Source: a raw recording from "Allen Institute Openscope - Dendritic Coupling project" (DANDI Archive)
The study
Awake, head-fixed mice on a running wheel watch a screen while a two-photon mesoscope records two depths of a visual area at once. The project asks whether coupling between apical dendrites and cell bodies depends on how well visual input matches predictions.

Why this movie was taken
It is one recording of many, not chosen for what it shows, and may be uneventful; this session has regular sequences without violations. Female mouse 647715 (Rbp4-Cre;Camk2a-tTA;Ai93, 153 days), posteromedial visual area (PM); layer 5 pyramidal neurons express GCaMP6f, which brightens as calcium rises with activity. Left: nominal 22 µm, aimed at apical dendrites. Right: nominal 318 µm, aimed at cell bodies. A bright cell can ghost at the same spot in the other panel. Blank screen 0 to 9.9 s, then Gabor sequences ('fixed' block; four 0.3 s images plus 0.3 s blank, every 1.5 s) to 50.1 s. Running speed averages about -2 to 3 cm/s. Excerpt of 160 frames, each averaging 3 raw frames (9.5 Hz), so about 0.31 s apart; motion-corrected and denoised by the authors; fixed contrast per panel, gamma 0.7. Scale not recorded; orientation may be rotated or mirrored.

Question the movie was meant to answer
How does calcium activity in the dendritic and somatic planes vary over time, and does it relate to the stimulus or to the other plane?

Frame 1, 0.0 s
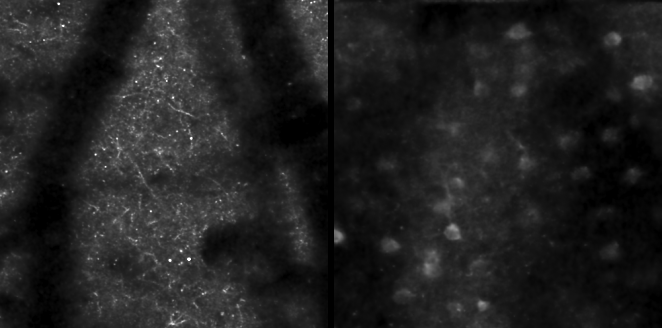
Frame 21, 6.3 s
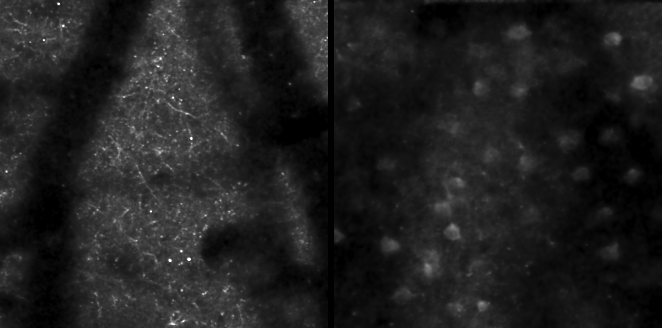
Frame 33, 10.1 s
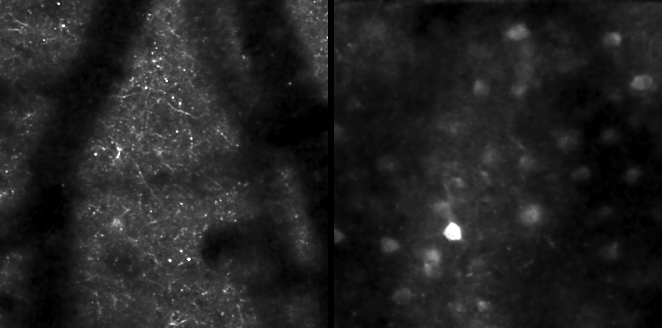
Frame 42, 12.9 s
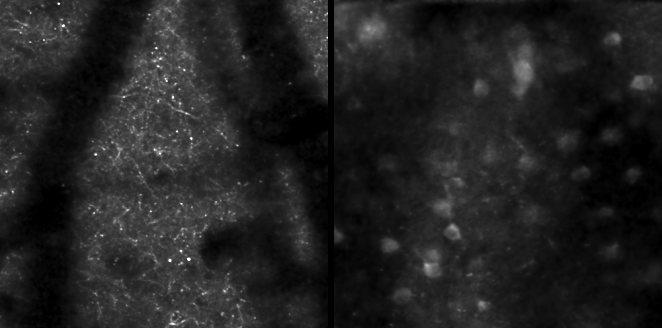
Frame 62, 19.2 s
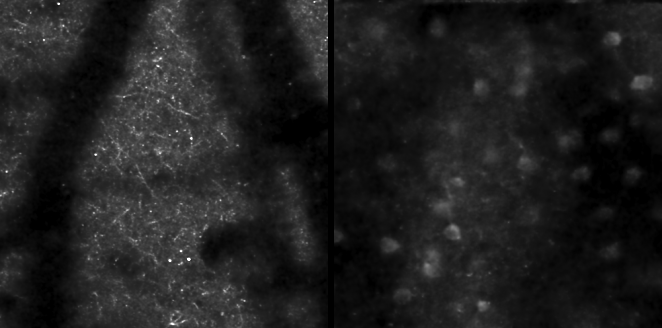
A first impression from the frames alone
Visible processes lean the same way, so a soma's tuft may not lie directly above it. Seen: the long process of the process-bearing cell, the short process of the lower pair cell and the thin process by the upper-right soma all leave toward the same upper-left side. The spot that brightens with the blurred right-hand cell is displaced in a similar direction. Established: apical trunks run roughly parallel, and a tilted imaging axis makes them appear slanted in a single plane. Inference: over roughly 300 µm of nominal depth, even a modest tilt could move a neuron's tuft well to one side. Asking for a bright soma at the matching position would then miss true pairs and favour false ones, including the 24.9 s candidate.

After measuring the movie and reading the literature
Dendrite activity may sit sideways from its somata
In this 50-second two-depth recording, 11 of 17 testable cell bodies had their best-matching dendrite activity concentrated about 90 pixels up and to the left rather than directly above, but the pattern depends on the last part of the recording and no tissue stack is available to confirm that the paired pieces belong to the same neurons.

A pyramidal neuron's apical dendrite climbs from its cell body to a tuft near the brain surface. If the microscope looks down at an angle to that climb, the tuft appears beside the soma. The first reader inferred this from processes leaning alike, and proposed searching for one common offset between somatic and dendritic activity.

The conclusive test, tracing trunks in a z-stack, cannot be run. The activity test is positive over the whole movie but fails on frames 1-80 (p=0.40) and 1-120 (p=0.58), so the result depends on the last part.

The processes: five hand-drawn ones point up to up-left (98-131 degrees), one cell points up-right, and the upper-right process touches two somata. The spots by the blurred cell are genuine, following 4 of 4 soma events, r=0.79. Long in-plane runs are too flat for modestly tilted trunks, so they are likelier oblique or basal dendrites (inference). They are weak support.

The activity: unmasked maps recover crosstalk ghosts near zero displacement. With somatic footprints masked, matching upper-plane structure concentrates at (-80,-48) px; p=0.007 against shuffled positions. There 11 of 17 testable cells rank above 0.75 and 2 below 0.5; 14 of 31 cells cannot be tested. Held-out cells rank 0.76 against 0.51. Odd frames, even frames and removal of the busiest frames keep the peak. None of nine mismatched panel pairs passes.

Against it: coarser smoothing weakens it (p=0.06), a vertically mirrored position is also raised (10 of 19), a third of bootstraps land elsewhere, and the largest branches taken first do not point to it. I designed the analysis after seeing the movie.

Could processing make it? Motion correction, three-frame averaging and denoising would not be expected to carry a signal 90 px between panels (inference; no raw version was tested). Averaging to 0.31 s makes unrelated events look simultaneous, and a 50 s excerpt leaves few events per pair, so chance is the main alternative. Lateral misregistration between planes would give the same offset.

Elsewhere, one other mouse gives up-left peaks on two days, but held-out support is clear only on one, which also has a mirror peak. This movie's offset fails in every other movie; one mouse shows nothing and one session is untestable. I claim no common direction across animals.

The 24.9 s pair shares one of three comparable soma events, and the offset offers no better partner.

The nearest opened paper paired compartments by z-stack. What is left as new is a tentative, activity-derived offset in one field; its cause, and whether paired pieces share a neuron, are untested.

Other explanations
1. Instrument rather than tissue (planes not laterally registered, or focus axis not along the cortical normal): same image-space offset, not separable here; about half of the 0.65. 
2. Chance alignment of a few shared events, or synchrony of unrelated neurons: about 0.3. For: early frames fail, few events per pair, raised mirror position. Against: position shuffle, leave-one-out, mismatched panels. 
3. Crosstalk ghosts: real (r up to 0.89) but at about (-3,-6) px and masked; cannot by themselves give a peak 90 px away. Under 0.05. 
4. Visible processes are oblique or basal dendrites, not trunks: about 0.65 for the long ones. An 18-40 px run inside one optical section is far flatter than a 20-degree trunk would show (inference, assumed scale). Thus the reader's premise is weak even if its prediction holds. 
5. Tufts vertically above: zero displacement scores at the 49th percentile after masking, but the mask removes 16-18 px round each soma, so this is not excluded.

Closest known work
Nearest: PMC6974354 (opened, passages): L5 soma, trunk and tuft imaged semi-simultaneously in mouse V1, with each neuron followed along its trunk and reconstructed from a z-stack. Same: soma-tuft co-activity in L5. Differs: pairing is anatomical; the passages read report no population-wide lateral offset. Left as new: only a tentative offset read from activity alone, in PM. 
PMC10860604 (opened, passages): OpenScope somata and distal dendrites in V1; states they were not recorded in the same neurons and calls for multiplane imaging. No pairing, no offset. 
PMC10192216 (opened, passages): that study's dataset; matches ROIs across days, not compartments. 
PMC4951199 (abstract only): 2p-RAM mesoscope, axial resolution 4.09 um at centre. 
That dendrites look slanted when the imaging axis is off their axis is general knowledge.

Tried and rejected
Automatic process angles: missed the visible processes. Unmasked displacement map: ghost peak at (0,-8), kept as positive control. Independent time-shift null (z 14.9): too lenient, breaks synchrony, one cell counted twice; replaced. At the strictest pixel threshold (r>0.65) that first map peaks elsewhere, (104,-124). Its maximum-density test by position shuffle was marginal (observed 0.0191, null 95th percentile 0.0182). Search from the 19 printed upper-plane branches: best somata at inconsistent displacements. A direction shared across mice: the main offset fails in every other movie, so withdrawn as a claim. 24.9 s candidate: branch (146,99) and soma (144,86) share 1 of the soma's 3 comparable events (frame 81; branch flat at 3 and 104), and the brightest rise near the offset-predicted soma place is only 0.036 against 0.73. Doubtful, not excluded; the second point also means the offset offers no better partner. The small soma (149,305) correlates better, r=0.68, at 206 px away.

